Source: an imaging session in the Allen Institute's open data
# Cells that report a motion after it has gone

One neuron in this mouse's visual cortex stays quiet while a field of dots streams upward across the screen. When the dots vanish, it fires, and its fluorescence roughly doubles. If the dots were moving horizontally, it does almost nothing. It signals which way the world was moving a moment ago.

It is the clearest of 38 such cells, spread over four visual areas. They belong to a wider pattern in this session: some of the most specific signals came from cells that wide-field motion alone drove weakly or not at all. One group fired when that motion ended, a second answered a small patch mainly when the background was absent, and a third fired when the patch moved against it. The wide-field motion, meanwhile, had a grip on the animal itself, pulling the eye along and, chiefly in one direction, prompting the mouse to move.

## The circuit and the experiment

When an animal moves, the whole retinal image slides. When something else moves, only a piece of the image does. Visual cortex has to keep the two apart. In the mouse, primary visual cortex (V1) feeds a ring of smaller areas, among them the anterolateral (AL), anteromedial (AM) and posteromedial (PM) areas. These three are known to follow coherent motion more strongly than V1 does (Sit and Goard, 2020).

This Allen Institute OpenScope session recorded all four at once in one adult male mouse, head-fixed on a wheel, with no task recorded. Excitatory neurons carried the calcium indicator GCaMP6f and were imaged about 9.5 times a second at two depths per area, between 130 and 250 µm, in layer 2/3. There were 650 cell bodies: 265 in V1, 195 in AL, 102 in AM and 88 in PM. Response sizes below are percentage changes in fluorescence, an indirect measure of firing.

The mouse saw 1,989 one-second displays of moving dots, separated by half a second of dark screen. Each was a screen-filling background, a small round patch, or both, with the patch moving opposite or at right angles to the background. The background moved forward (toward the nose), backward or upward. Successive blocks varied coherence (the share of dots moving together), density, speed and patch size. Twelve minutes of flashed spots ended the session. Forward and backward, and the patch's usual width of about 20 degrees, assume the standard screen placement.

The ordinary response was present. Activity rose within about 0.1 s of dot onset, and displays with a coherent background raised the signal by at least 3% in 200 cells: 49% of those in V1, 35% in PM, 18% in AM and 11% in AL. In 104 of them the response depended on direction. Many weak responses, especially in V1, were shared with the glow from surrounding tissue, and subtracting that glow in full, a harsh test, leaves about 110 responsive cells.

## A largely separate population fires when motion ends

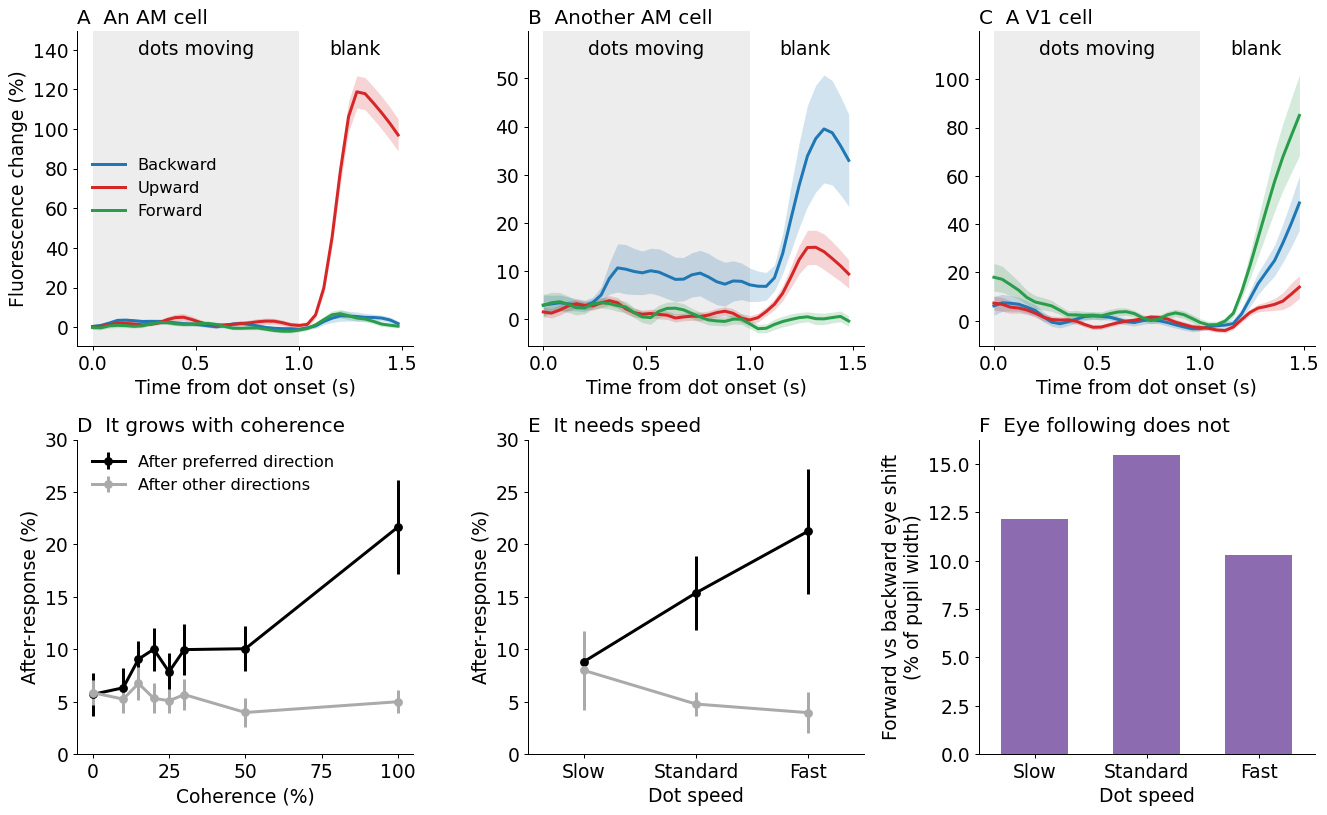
*A–C: three strong examples, averaged over trials that followed a lone patch. D, E: averages over direction-selective after-responding cells. F: eye following at the same three speeds. Bands and error bars in all figures are standard errors.*

Fifty cells, 8% of the total, brightened by at least 3% just after a coherent background disappeared. Only about one in seven was also brighter during the background than during a lone patch. In 38 of the 50, the after-response depended on the direction just seen. These made up 4% of cells in V1, 5% in AL, 8% in AM and 11% in PM. Their signal reached half height 0.18 s after the dots vanished and peaked at about 0.35 s. The median cell rose by about 10%.

The preference was stable. Of 25 cells that could be picked out from half of the trials, 24 kept their preferred direction in the other half, where they rose by 19% after that direction and 5% after the others. The estimated firing of the few dozen after-responding cells identified the vanished direction on 75% of trials, against a chance level of 33%. All 650 cells together managed 86% while the dots were still on screen.

After-responses covered the three directions about evenly. Upward motion was the favourite of 15 of the 38 cells, but of only 12 of the 104 that were selective during motion.

Dimming of the screen explains only a small part. Incoherent dots, which give off the same light, left an after-response of about 6%, whereas fully coherent dots in the preferred direction left 22%. Speed mattered too. At about a quarter of the standard speed, selectivity vanished (9% after the preferred direction, 8% after the others). At twice the standard speed it was strongest (21% against 4%).

That argues against eye movements as the cause, because the eye followed slow dots at least as far as fast ones. In most of the 38 cells the preference survived allowing for eye movement, pupil size and wheel movement. It was present when the mouse sat still, and all 38 after-responses survived full subtraction of the surrounding glow.

One possible mechanism is rebound. Direction-tuned inhibition would hold a cell down during the motion, and the cell would overshoot on release. That is a guess, and one result does not support it: on average the cells were no dimmer during their preferred direction than during the others. Calcium, however, shows little of what happens in a cell that is already silent. Nor were they uninformative during motion, when they gave the direction on 60% of trials. The after-response also faded from 24% in the first block to 11% in the last, while responses during motion held at about 15%.

Other work has found V1 neurons that fire when a drifting grating halts, and traced this to a preference for slow or static patterns (Muzzu and Saleem, 2021). Here the dots vanished, leaving no static pattern to prefer. Mice also experience the motion aftereffect, the illusion of reversed motion after prolonged viewing (Samonds, Lieberman and Priebe, 2018). These cells might be a brief relative of it, but this session measured no perception.

## A background silences cells that respond to a patch

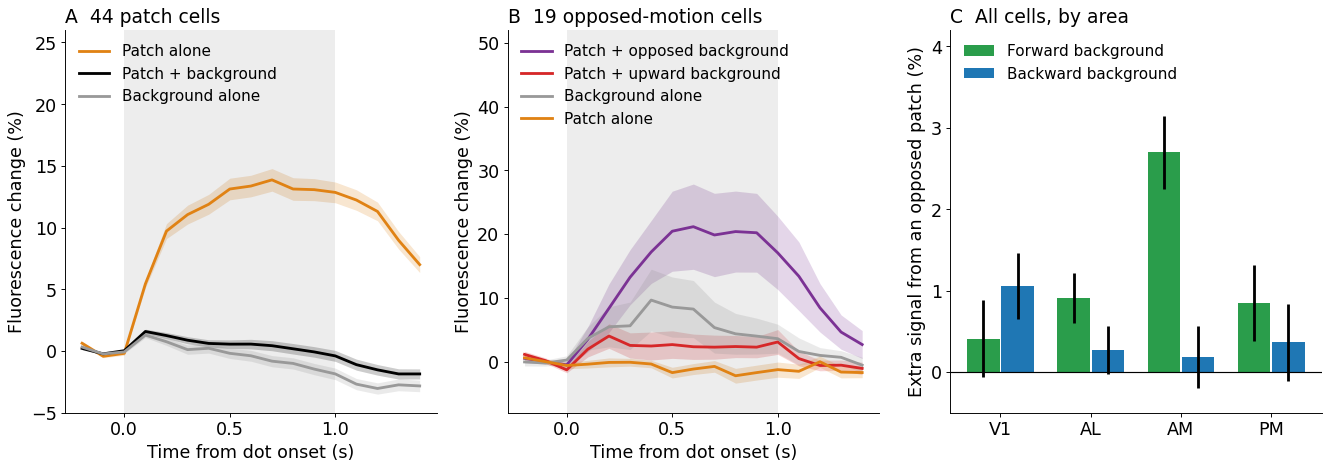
*A, B: responses on trials that played no part in choosing the cells. C: the change in each area's mean signal when an opposed patch is set into a background.*

Forty-four cells responded to the small patch on an otherwise dark screen. They were commonest in AM (13% of cells) and rarest in PM (3%), which may simply reflect where the patch fell. Adding a background cut their mean response from 12% to less than 1%, although the patch was still there, and 37 of the 44 lost more than half.

The background did not have to move coherently. Incoherent dots abolished the response just as well. What mattered was how many dots there were: a background six times sparser only halved it. The same restraint appeared in whole populations. The usual patch left V1's mean signal flat, but one about 45 degrees wide evoked 5.1%, three times the 1.7% evoked by dots covering the entire screen. Much of that signal was shared with surrounding tissue, but the cells' estimated firing also halved with the full screen. It did so in AM too, while firing in AL and PM showed no loss.

This looks like surround suppression, to which somatostatin-expressing inhibitory neurons are known to contribute in mouse V1 (Adesnik and colleagues, 2012). Two cautions apply. A full screen of dots is much brighter than a patch, so adaptation in the retina may contribute. And a few of these cells may simply prefer darkness: eight were active at the start of the four long pauses between blocks, although most were not.

## A few cells prefer a patch that opposes its background

Nineteen cells responded more to a patch moving against its background than to either part alone, where chance would yield about two. Six were in AM, six in PM, five in V1 and two in AL. Only two cells met the same standard for a patch crossing an upward background, the only right-angle arrangement shown.

In a later block, the 19 cells gave 18% to the opposed pair, 6% to the background alone and nothing to the patch alone. Seventeen exceeded the sum of the two parts. The same patch on an upward background gave just 3%. With incoherent dots the patch added nothing, so its outline is not enough. Responses were the same on trials with small and large eye movements.

The extra signal was slow, reaching half height at about 0.36 s, long after the first response to the dots. It all but disappeared at the fastest speed, the very speed that best drove the after-responding cells, and no cell belonged to both groups.

In AM, a backward patch on a forward background raised the mean signal by 2.7 percentage points, and the mirror arrangement by 0.2. Four cells supplied half of that rise, however, and the difference was not reliable when the mouse was still, so it need not be a trait of the area.

Mouse V1 is known to respond more to a figure than to its background when the two differ in orientation (Schnabel and colleagues, 2018). These cells suggest a counterpart for motion, and their delay would fit a computation that takes several passes through local or feedback connections. They need not represent an object, though. A cell with neighbouring input regions that prefer opposite directions, lying across the edge of the patch, would behave the same way. Receptive fields could not be mapped here to settle this.

## Forward flow moves the eye and the mouse

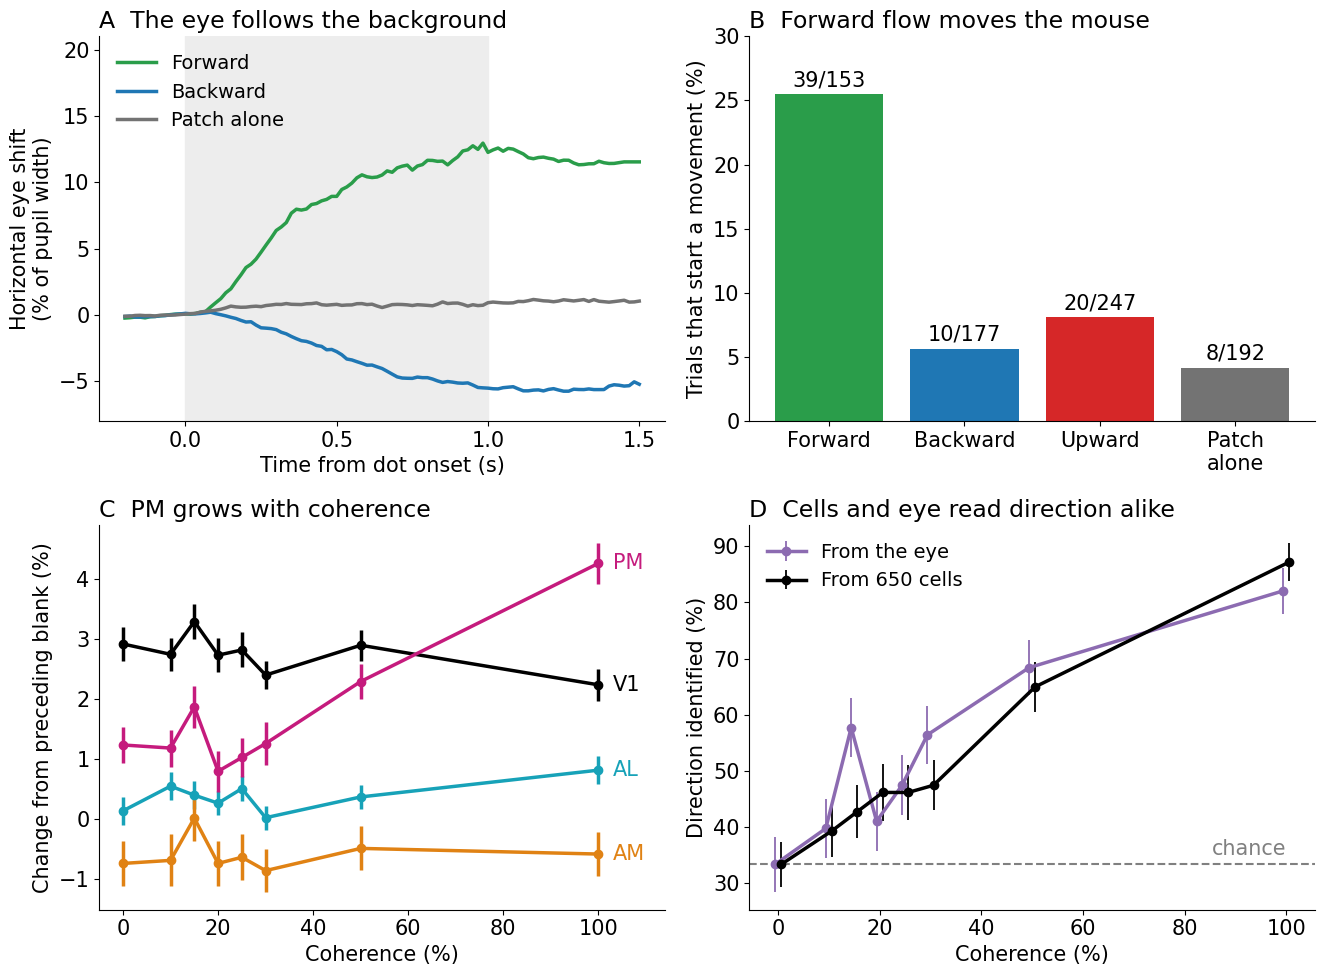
*A, B: behaviour during fully coherent displays, with eye shifts shown as medians. C: each area's mean response to displays with a background. D: how often one trial reveals which of three directions was shown, from the eye's displacement or the cells' estimated firing.*

The eye began to follow the background within about 0.15 s. In one second at the standard speed it travelled 12% of a typical pupil width with forward flow and 5% with backward flow. A lone patch barely moved it, and when patch and background disagreed, the eye went with the background. This is the optokinetic reflex, which steadies the retinal image. The brainstem nuclei that drive its horizontal part are known to prefer motion toward the nose, as do the cortical neurons that project to them (Liu and colleagues, 2023).

Less expected was that the body shared the bias. This was a sedentary mouse, moving about 15% of the time and typically at only 3 cm/s. Yet when it was sitting still, one second of coherent forward flow set it moving on 39 of 153 trials, or 25%. Backward flow did so on 6%, upward flow on 8% and a lone patch on 4%. The movement began a median of 0.6 s after the dots appeared and typically covered about 2 cm before the next display. Forward flow led in all four blocks, though barely in the first. Every direction gave off the same light, so the trigger was the motion itself.

Whether cortex shares the bias is unclear. Of the 104 cells that were direction selective during motion, 57 preferred forward and 35 backward, but forward flow also moved the mouse, and movement raises activity. Among cells that told the two directions apart on still trials alone, the split was nearly even (about 24 against 20).

Forward flow is what an animal sees when it slips backward, and the movements may be an attempt to regain its footing. They could equally be a startle, since only about two thirds carried the wheel forward. Nothing here shows that cortex causes them.

## PM responds to coherence, and the eye reads direction about as well as the cells do

As the dots went from nearly random to fully coherent, PM's mean response tripled, from 1.4% to 4.1%. The rise appeared at both depths and on still trials. It was in the same direction in 78% of PM cells, although five cells supplied about 60% of it, and all that remained after full subtraction of the surrounding glow. V1's response fell slightly, from 2.9% to 2.2%, and AL's barely rose. AM's did not change, which disagrees with Sit and Goard, who found AM the most coherence-sensitive area. They also found that sensitivity varies across the visual field, so the small piece of AM sampled here may not be typical.

A flat average does not mean an area ignored direction. With 85 cells from each area, estimated firing identified fully coherent motion on 66% of trials from V1 or PM and 59% from AL or AM. A plausible reading is that V1 redistributes a roughly fixed amount of activity among its cells, while some PM neurons pool many inputs that agree and so gain when the dots do.

In the coherence block all 650 cells together reached 87% at full coherence and 65% at half. The eye's displacement alone gave 82% and 68%. Even at coherences of 10–25%, cells and eye both separated forward from backward, weakly and equally well (0.66, on a scale where 0.5 is chance and 1 is perfect). A tiny sample of cortex thus carried about as much direction information as a reflex that presumably pools motion over much of the retina.

## Small movements double activity, except in AM

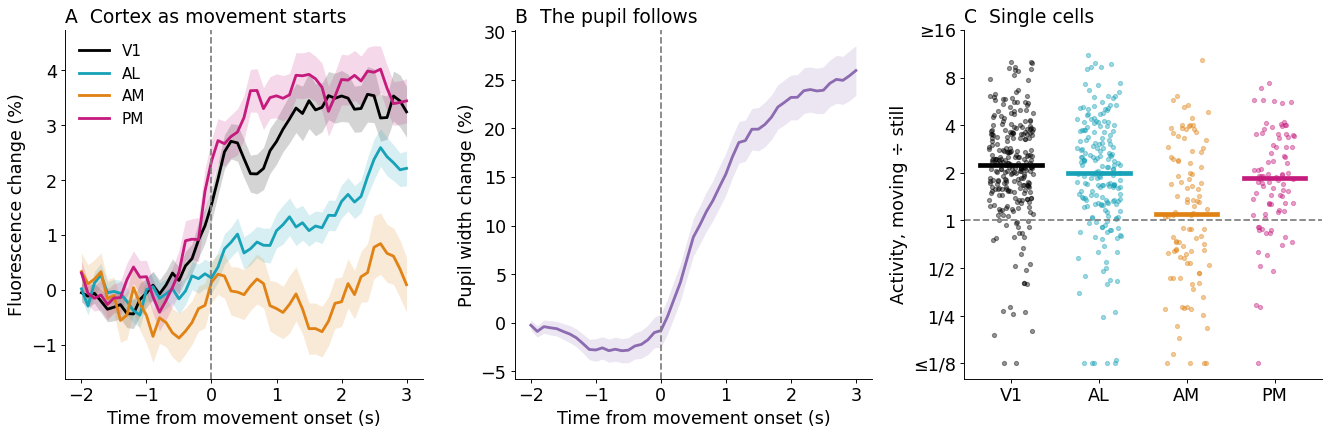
*A, B: averages over 79 movement onsets, with the usual response to the display removed. C: each dot is a cell and each bar a median.*

Running is well known to boost mouse visual cortex. Here a shuffle of the feet was enough. On trials with wheel movement, the median cell's estimated firing was 2.2 times higher in V1, 1.9 times in PM and 2.0 times in AL (1.5 among AL cells with clear calcium transients). In AM the factor was 1.1. AM was divided more than it was indifferent: 43 of its 102 cells rose with movement and 16 fell, compared with 190 and 6 of the 265 in V1.

V1 and PM began to rise about 0.3 s before the wheel clearly turned. The evidence for this lead is modest: in V1 it vanished with the surrounding glow subtracted, and the wheel was already creeping, so it may reflect a shift of posture. The pupil came later. It was unchanged at movement onset and 15% wider a second afterwards. Rapid eye movements belonged to the same episodes: 87% of 195 fell within half a second of wheel movement, in windows covering only 26% of the session.

Arousal seemed to matter even without movement. Each background constricted the pupil by about 20%. Allowing for that, V1 and AL in the still mouse were about a fifth more active when the pupil was large than when it was small, while PM and AM changed little.

The movement boost was similar with only a small patch on the screen, which points to a general change of state, probably carried by neuromodulatory or motor-related inputs. Why this piece of AM escapes it is unknown. It may receive less of that input, or more inhibition alongside it.

## Cells that the dots left cold

No dot display, starting or ending, raised the signal by 3% in 253 cells, or 39% of the total. If smaller changes are counted, the share falls to 18%. Among the 253 were 105 that seldom produced a clear calcium transient. Most of these were in AL, so that area's weak showing may partly reflect poor signal.

The other 148 were plainly active. Seventy-nine of them rose with movement. Sixty-three, or 43%, were more than twice as active during the flashed spots as during the dots, compared with 21% of the active cells that did respond to dots. Many were therefore probably waiting for a different stimulus or a brighter screen. Downward motion, for one, was never shown.

## What this session suggests

These are results from one mouse and one small field per area, so differences between areas may partly reflect which part of the screen each field represented. Within that limit, the upper layers of visual cortex hold, alongside cells that follow wide-field motion, largely separate sets for its end, for an isolated patch and for a patch moving against the flow. These three sets each comprise only 3–8% of cells and are easily lost in an area's average. Whether the after-response really is a rebound from direction-tuned inhibition is a question that recording the membrane voltage of one such cell could answer.

